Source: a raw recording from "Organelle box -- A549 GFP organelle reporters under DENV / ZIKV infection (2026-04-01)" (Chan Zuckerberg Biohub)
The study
Live human A549 lung adenocarcinoma cells, each well carrying one GFP-tagged organelle marker, were imaged in 3D every 6 h, with replicate wells uninfected or given Dengue or Zika virus. The collection allows organelles and cell shape to be compared between conditions.

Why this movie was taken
It is one of 16 Zika fields with this marker (wells B5 and B6); this one is from well B5. It was not chosen for what it shows and may be uneventful. Left: GFP-tagged TOMM20, marking the mitochondrial outer membrane, as the archive's maximum projection, which may miss part of the cells' depth. Right: label-free phase reconstructed from brightfield, one plane, same field. Both are grey; 0.352 µm per pixel. There are 4 frames, at 0, 6, 12 and 18 h after the first. Filming began a few hours after virus was added; exact delay and dose are not given. No channel reports which cells are infected. Cells can move, divide or detach unseen between frames. GFP is shown with fixed contrast and gamma 0.7, and the brightest parts can saturate. Bleaching, drift and focus are uncorrected. Fields of one well may overlap.

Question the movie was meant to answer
Do mitochondrial arrangement and brightness, cell shape or cell number change over 18 h in a Zika-exposed well, and if so, how and in which cells?

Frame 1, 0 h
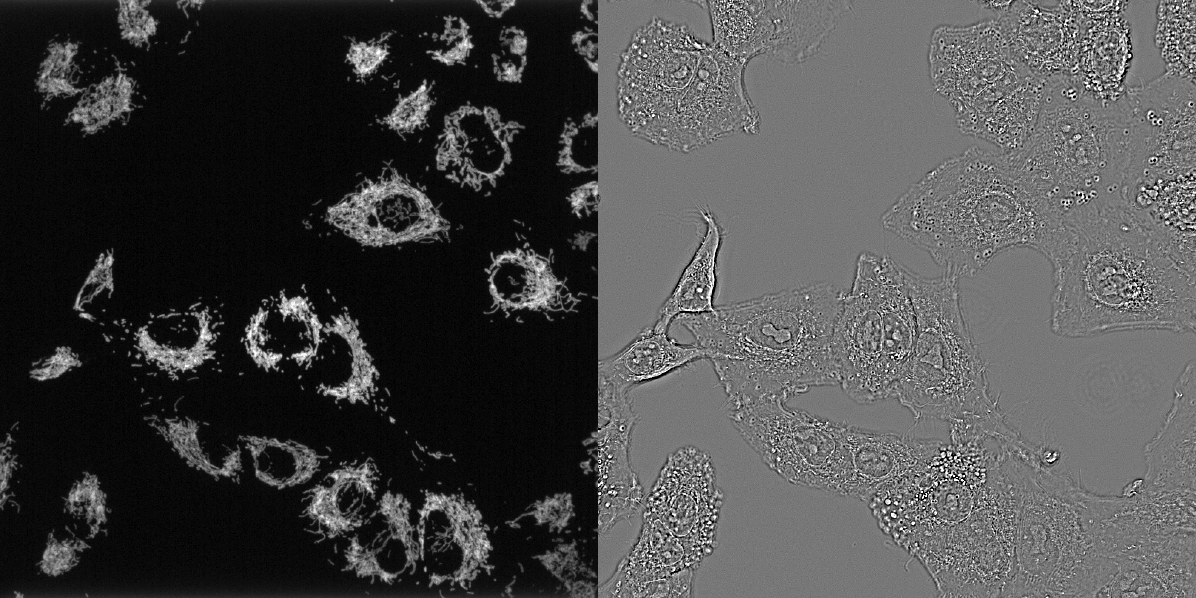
These A549 lung carcinoma cells build their mitochondria into a network that microtubule motors spread through the cytoplasm and that fission and fusion constantly remodel. TOMM20, an import receptor for proteins made in the cytosol, outlines that network on its outer membrane. Zika virus copies its RNA on remodelled ER, which touches mitochondria. Other studies report both fragmented and elongated mitochondria after flavivirus infection, so the experiment asks whether shape, position or abundance shifts here.

A few hours after virus addition, the cells look viable: most are flat and well spread in loose islands, with clear nuclei and nucleoli and open substrate between them. Their mitochondria crowd around the nucleus, leaving most of the thin outer cytoplasm sparsely occupied. The networks already differ: the spindle-shaped network in the upper middle is long and interwoven, with filaments passing over or under its nucleus in the projection, whereas two neighbouring central cells carry shorter, denser pieces and scattered fragments. Several cells are packed with round granules, probably lipid droplets or vacuoles, and two at the left are narrow and compact.

This diversity may simply reflect cell cycle, metabolism or crowding. Without an infection marker, it is the baseline for later change, not evidence of infection.

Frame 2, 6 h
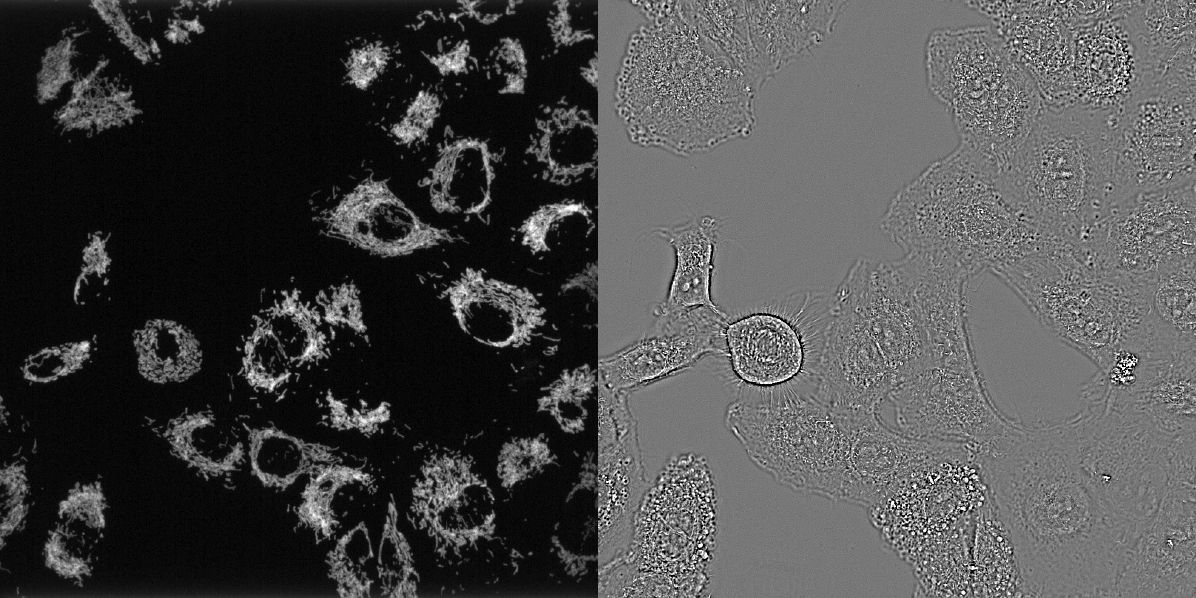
Two cells are probably in mitosis, in different postures. The flat, stellate cell beside the two narrow ones has rounded up, leaving retraction fibres fanned around it, as cells do when they disassemble adhesions to divide. Its mitochondria, formerly a crescent beside the nucleus, now form an even ring of short pieces around an organelle-free centre. Mitotic kinases normally drive such fission, so here fragmentation needs no viral cause; early detachment is possible, but the tidy outline argues against it. In the cell beyond the spindle-shaped one, nucleus and nucleoli have given way to a short bar, probably a metaphase plate, yet that cell stays flat and its mitochondria remain long threads in an oval around the cleared centre.

In the central pair, one cell's single crescent has been replaced by two smaller masses, perhaps from an unseen division or from redistribution around one nucleus. Cells are also advancing over open substrate: the space beside this pair is now an enclosed, roughly triangular gap, and the cell across it has moved toward it, keeping its lopsided mitochondria.

The spindle-shaped cell keeps its long filaments, and most cells remain spread, so no field-wide mitochondrial collapse is apparent. A refractile clump without a TOMM20 network at the gap's rim is probably debris, so an unseen cell loss cannot be excluded. Infection status remains unknown.

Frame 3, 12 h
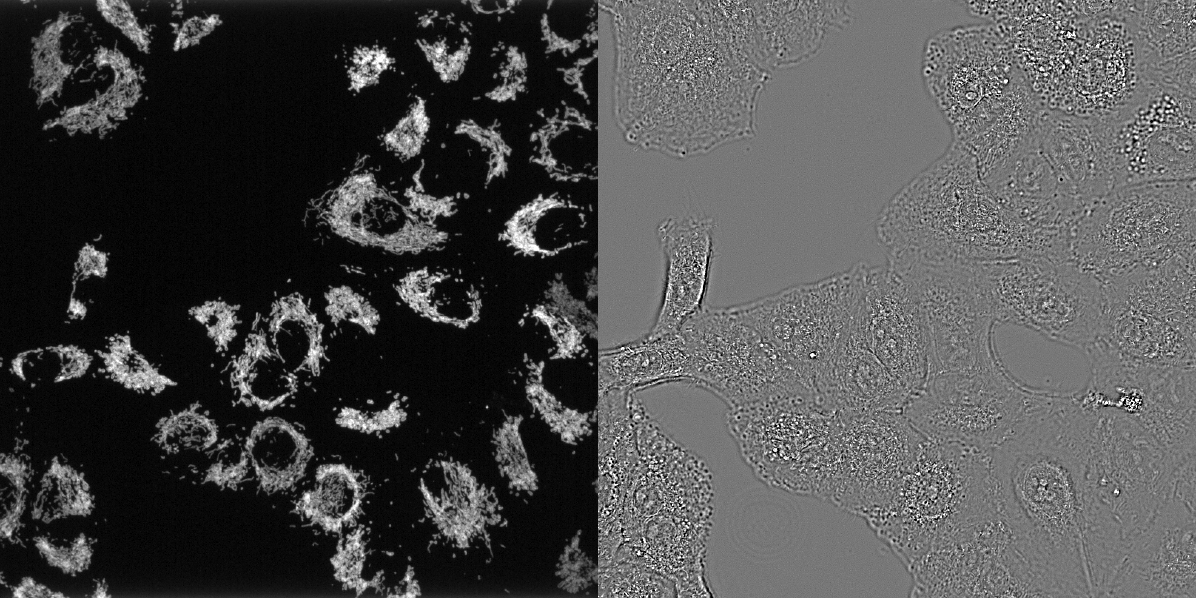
Both mitotic cells have most likely completed division. The rounded cell's ring of mitochondria is gone, and two compact networks now lie in flat cells that bridge the narrow pair and the central island; its daughters probably re-adhered and spread, which argues against detachment. Where the flat cell carried its metaphase-like bar, there are now two nuclei and two separate crescents. The two smaller masses from the central pair also persist apart in what look like separate cells, favouring the unseen division over redistribution.

The island is closing its internal gap to a small oval, less than half its area at 6 h, as bordering cells spread or migrate inward. The cell just above the gap has shifted toward the centre, and its long threads have shortened to rods.

Mitochondria are shortening in some other cells too. The crescent below the gap now consists of short, rounded pieces, suggesting local fission or swelling, and a granule-rich cell at the upper margin of the island has turned its fine mesh into coarse beads, yet the spindle-shaped cell keeps its long filaments. TOMM20 is about a fifth brighter per mitochondrial area than at 6 h, in most tracked cells including the spindle-shaped one; a shift shared by such different cells may be focus or illumination as much as more protein. Such differences in shape could reflect recent division, stress or infection; proliferation continues and no widespread cytopathic effect is visible.

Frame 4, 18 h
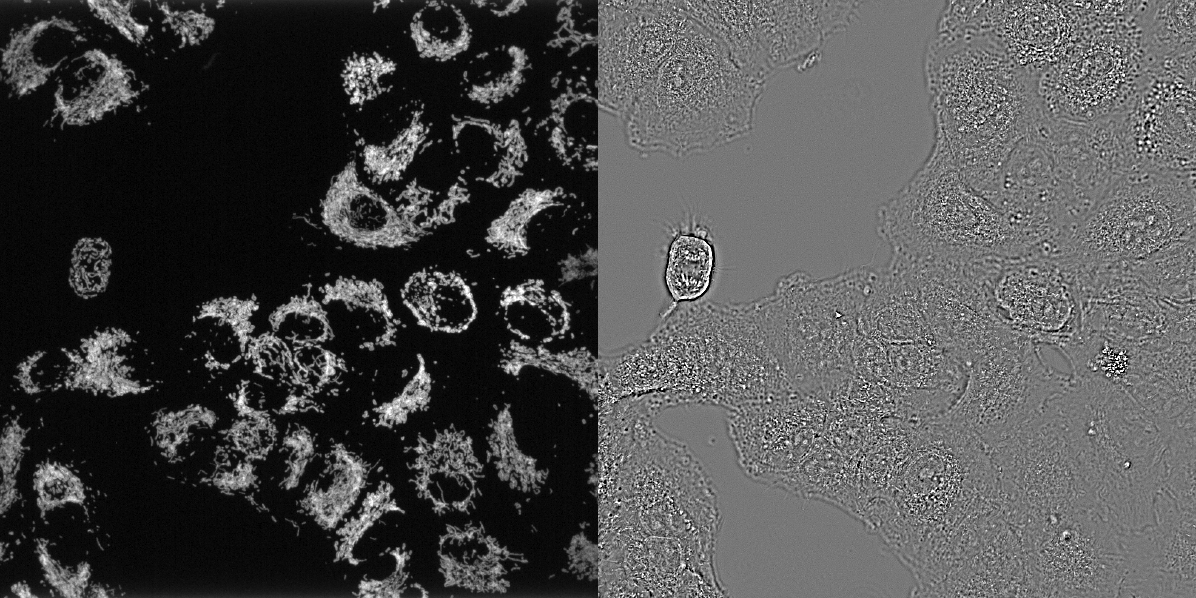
The population is still dividing and closing its gaps. The upper narrow cell of the left-hand pair has rounded up on retraction fibres, and its mitochondria have become short pieces lining an oval body. Two bar-like densities about 9 µm apart could be separating chromosomes, suggesting anaphase. The gap has shrunk to a sliver as neighbours advance.

Fragmentation is now clear in several cells that show no sign of division. The cell above the gap has become compact and sharply outlined, its crescent now a ring of short, bright pieces. No chromosome plate is visible inside it, and the next cell along carries a similar ring of fragments while staying flat, so rounding alone does not explain the pattern. The granule-rich cell at the upper margin keeps separate beads, and the cell below the gap keeps short, rounded pieces, so their fragmentation is not just a brief mitotic state. Early mitosis remains possible for the compact cell; stress- or infection-related fission could explain all of them. In contrast, one central cell carries long, sparse, looping filaments and the spindle-shaped cell keeps its dense network.

Over 18 h, I see no uniform mitochondrial collapse, dimming or cell loss. The clearest changes track division and spreading, with patchy fragmentation besides. An uninfected field of the same series also contains cells with short, bead-like mitochondria, so fragmentation alone does not identify an infected cell.

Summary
A549 cells keep a TOMM20-outlined mitochondrial network around the nucleus, and motors, fission and fusion reshape it as cells divide and move. Over 18 h the cells mainly proliferated and filled space: bare substrate fell from about 35% to 21% of the field while mitochondria-covered area rose from about 20% to 30%. At 0 h most were flat, in loose islands, with networks already differing between neighbours. By 6 h one edge cell had rounded onto retraction fibres, its mitochondria a ring of short pieces, and a flat cell in the upper-right group showed a metaphase-like bar inside an oval of long mitochondria. By 12 h each had been replaced by two separate networks, most likely daughters. The central pair probably gained a cell by an unseen division before 6 h. At 18 h the upper narrow cell had rounded, apparently in anaphase. Mitochondria also shortened in cells not visibly dividing: the one below the gap and a granule-rich one by 12 h, and by 18 h the compact cell above the gap and its flat neighbour, cause unknown. Meanwhile spreading or migrating neighbours narrowed the internal gap to a sliver. The upper spindle-shaped cell kept an extensive network throughout.

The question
The movie partly answers it. Mitochondrial arrangement and cell shape change in individual cells: the dividing cells and their probable daughters, and the several cells whose networks fragmented. Cell number probably rises through division, although cells crossing the field edge prevent an exact count, and unseen losses remain possible. TOMM20 brightness per mitochondrial area dipped slightly at 6 h, rose about a fifth by 12 h and ended roughly a tenth above the start. Most single cells followed through, at least in part, to 12 h, so focus or illumination could contribute. One uninfected field dimmed by about a fifth over the same time, but one field per condition is too few to assign that to virus. That uninfected field also shows division, closing gaps and many short mitochondria. Whether Zika caused any change is not answered: infected cells are unmarked and 6 h gaps hide transitions. Absence of widespread damage does not show absence of infection.

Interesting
1. The fragmented cell below the gap may be one of the central pair's daughters. At 12 h its mitochondria are short and rounded while its probable sister's look more networked; by 18 h the two look alike. Unequal inheritance, stress or infection could give such a lag. Confidence is low because the division was unseen. Imaging every 10 minutes, then staining for Zika envelope protein, would test this.

2. Fragmentation is patchy: a beaded network, two rings of fragments and a long-filament cell coexist at 18 h. Zika fragments mitochondria in trophoblast and retinal pigment epithelial cells (PMC10539660, PMC7381349), so uneven infection is one explanation, but uninfected cells here can look similar. Confidence is moderate for the pattern, low for cause; scoring mitochondrial length against viral antigen in many cells would test it.

3. Granules change in opposite directions in different cells. They look less prominent at lower left and lower centre by 18 h, persist in cells at the top of the upper-right group, and build up by 12 h in a right-edge cell that had few at 0 h. Loss could be lipid-droplet consumption, which Zika promotes in hepatoma cells (PMC9667116), or cell flattening, but gain argues against one field-wide effect. Confidence is low, because phase shows one plane. Lipid-dye volumes in infected and uninfected wells would distinguish these.

